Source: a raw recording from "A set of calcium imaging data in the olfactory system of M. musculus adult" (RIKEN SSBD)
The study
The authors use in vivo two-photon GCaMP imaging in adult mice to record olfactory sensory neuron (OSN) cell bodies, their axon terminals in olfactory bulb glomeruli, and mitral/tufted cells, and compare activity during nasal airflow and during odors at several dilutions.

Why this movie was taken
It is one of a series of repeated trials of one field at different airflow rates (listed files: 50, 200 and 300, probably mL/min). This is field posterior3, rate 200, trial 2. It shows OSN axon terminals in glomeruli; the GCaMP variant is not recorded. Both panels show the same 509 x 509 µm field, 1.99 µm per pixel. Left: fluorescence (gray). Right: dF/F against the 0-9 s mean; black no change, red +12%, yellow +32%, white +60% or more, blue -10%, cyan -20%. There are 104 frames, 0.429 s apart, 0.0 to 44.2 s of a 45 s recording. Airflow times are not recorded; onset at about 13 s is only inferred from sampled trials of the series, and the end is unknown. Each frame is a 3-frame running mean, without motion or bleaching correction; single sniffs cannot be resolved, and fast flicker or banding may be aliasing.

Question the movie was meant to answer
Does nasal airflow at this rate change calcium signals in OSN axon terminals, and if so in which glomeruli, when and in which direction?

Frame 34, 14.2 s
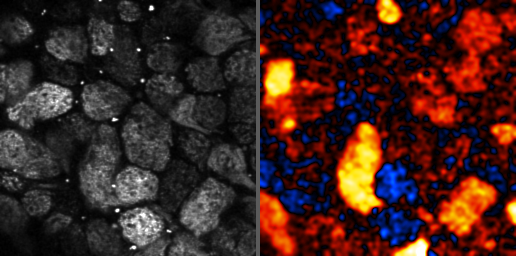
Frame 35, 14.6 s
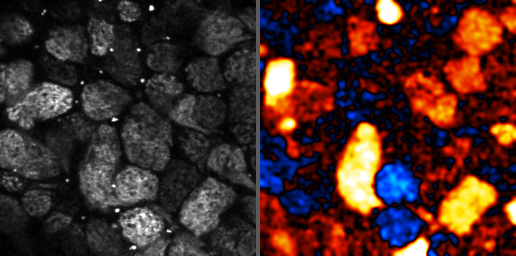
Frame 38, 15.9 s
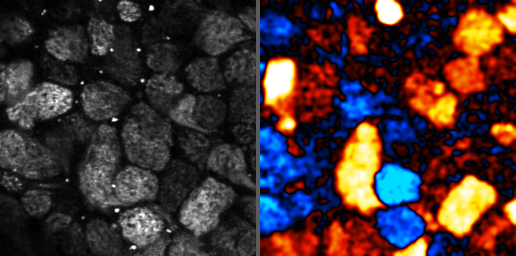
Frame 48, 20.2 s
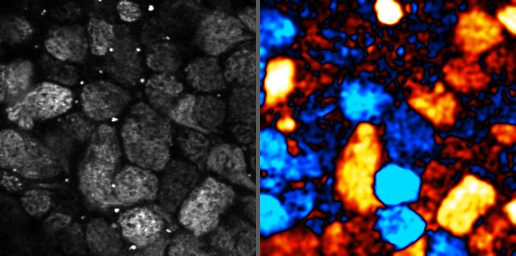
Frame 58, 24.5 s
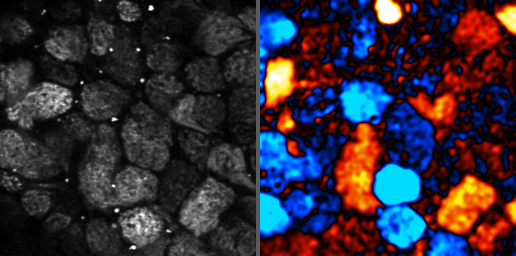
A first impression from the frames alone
Deep, slowly developing loss of terminal calcium beside a strongly excited neighbour. Frames: the round glomerulus falls from 14.2 s, passes the -20% limit by about 16 s, and recovers only by about 33 s, while the touching elongated one rises above 50%. The rise takes about 1 s; the fall deepens over seconds and outlasts the drive. Inference: if the drop is calcium, a sizeable part of this glomerulus's resting fluorescence reports tonic presynaptic calcium that airflow can remove. Candidates are lower OSN firing, airflow clearing an ambient ligand, or presynaptic GABA-B/D2 inhibition. Lateral inhibition from the neighbour is doubtful: the notes say that at rate 50 the neighbour returns to baseline while this glomerulus stays low. Sharp borders and repeat trials argue against focus drift.

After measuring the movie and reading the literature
Airflow dims one glomerulus while its neighbour brightens
In all six recordings examined of one spot in one mouse brain, air flowing through the nose made one smell-input cluster lose about 40% of its calcium-sensor glow over a few seconds, whether its touching neighbour stayed excited (five recordings) or was excited only briefly (one).

Odor input reaches the olfactory bulb through glomeruli, each filled by axon terminals of sensory neurons sharing one receptor. The first reader noticed one bright round glomerulus losing fluorescence during nasal airflow while a touching one brightened. No available test can show why: there is no calcium-insensitive marker, soma recording, drug or no-flow trial.

The fall itself is there, in 6 of 6 movies of this one field. In the main movie it has a time constant near 2 s, reaches -39% at 23.2 s and is back within 3% by 33 s, while the neighbour jumps to +81% and then sags. One detail needs correcting: it bottoms out near 23 s and recovers once a steadily driven glomerulus collapses; only the tail is slow.

Could processing have made it? Drift is at most 0.42 px, and the internal texture survives in all six movies, whereas a deliberate 3-pixel shift or 2-pixel blur is detected. The 3-frame mean stretches a sudden step only to about 1 s and leaves a 2 s fall unchanged. The unknown black level alters the depth (30-43%), not the presence. The right panel's clipping hides depth, but the gray panel does not depend on it.

The depth hardly changes with flow: -39% at rate 50, -42, -37, -40% at 200, -39 and -39% at 300, while the neighbour's plateau ranges from about zero to +53%. Inhibition coming specifically from that neighbour is therefore unlikely. But this invariance belongs to 1 of 4 suppressed glomeruli measured: two deepen with rate and one shrinks. I withdraw any general rule of saturating suppression. Also against my first reading, 17% of patches do rise briefly at rate 50, which leaves room for slow presynaptic inhibition.

The shrinking glomerulus sinks further just after flow ends in 5 of 5 movies at 200-300, one of them marginally, as if excitation had masked suppression. Trial order could also explain its trend, so this stays a lead.

The likeliest cause, inferred, is lower sensory-neuron firing that removes part of a tonic terminal signal. The round fall is slower than the excited rectangular glomerulus's offset decay, and no faster at high flow, so neither an abrupt stop in firing nor simple ligand washout fits neatly.

Suppression in sensory terminals is known. The nearest paper opened, PMC6768483, reports mild suppression of dorsal glomeruli by odor-free air and pressure; PMC7335155 reports inhibitory odor responses. What is left is the depth and repeatability in one identified glomerulus across three flow rates. The file name points to Figure 1D of the likely source, Iwata et al. 2017, which I could not read, so even that may be in print.

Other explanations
1. Peripheral drop in OSN firing (about 0.65): washout of a ligand, an inverse agonist or contaminant in the air, or changed breathing drive; not separable. Against simple washout: the round fall is no faster at 300 (2.1-2.4 s) than at 50 (1.7 s).
2. Presynaptic GABA-B/D2 inhibition (about 0.22). Against: at rate 50 no block stays above +15% at plateau while the round glomerulus is down 39%. In its favour, and against my first version: 17% of blocks (against 31-35% at rates 200-300) do rise early at rate 50, so a slow presynaptic effect triggered by that transient is not excluded; it would have to outlast it by about 8 s. Earlier work, cited in PMC7335155, finds GABA-B reduction largely intraglomerular.
3. Lateral inhibition specifically from the touching neighbour (about 0.05). Against: no scaling with its plateau (6 movies, 1 pair), no contact-side gradient (2 of 2 movies tested), no proximity effect (main movie, p(closer) 0.83; weak test). In favour: the neighbour always rises at or before the round fall.
4. Motion or focus (about 0.02): drift at most 0.42 px, texture kept in 6 of 6, controls work. A uniform axial shift between similar planes is not directly measured.
5. Haemodynamic, pH or other non-calcium change (about 0.05): unlikely from size, sharp borders and opposite signs side by side, but untested.
6. Display, averaging or baseline scaling (about 0.01): see full report.

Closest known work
Nearest paper opened: PMC6768483, OMP-GCaMP6f, clean air and vacuum at several flows. Same: OSN terminals, odor-free airflow, dorsal glomeruli 'only show mild response suppression'. Different: averaged z-scores relative to room-air breathing, freely breathing mice, external pressure. Left as new, in the passages I read: a deep fall of one identified glomerulus at three flow rates beside an excited neighbour.
PMC7335155 (opened): OMP-GCaMP3; inhibitory responses more easily detected in glomeruli than in OSN somata. Different: odors, carrier flow constant at 100 mL/min.
PMC6597857 (opened): clean-air inhalation suppresses some tufted and mitral cells; postsynaptic.
PMC9352350 (opened): no terminal suppression found in matched passages.
PMC3027679 (abstract only): flow rate reshapes odor responses in rat bulb.
Not opened, leads only: Inagaki et al. 2020 (citation); Xu et al. 2020 (PMC7444328, not in the collection).

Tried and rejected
Drift, blur, duplicate frames, saturation: rejected in six movies, with positive controls. Contact-side gradient: none at plateau in 2 movies. Proximity of suppressed to excited blocks: not found, main movie only, few independent glomeruli. Resting brightness predicts suppression: weak (Spearman -0.21 to -0.32); the bright-left glomerulus rises slightly in the main movie. Order of onset: elongated crosses 3 sd one to two frames before round, unsafe with a 3-frame mean. Bright puncta as a reference: too contaminated (median -3.5% in the main movie, range -39 to +9%; down to -45% in 200_1). Rejected from my first version: 'saturating suppression' as a general rule (1 of 4 glomeruli), and 'few glomeruli excited at rate 50' (true at plateau, not early).

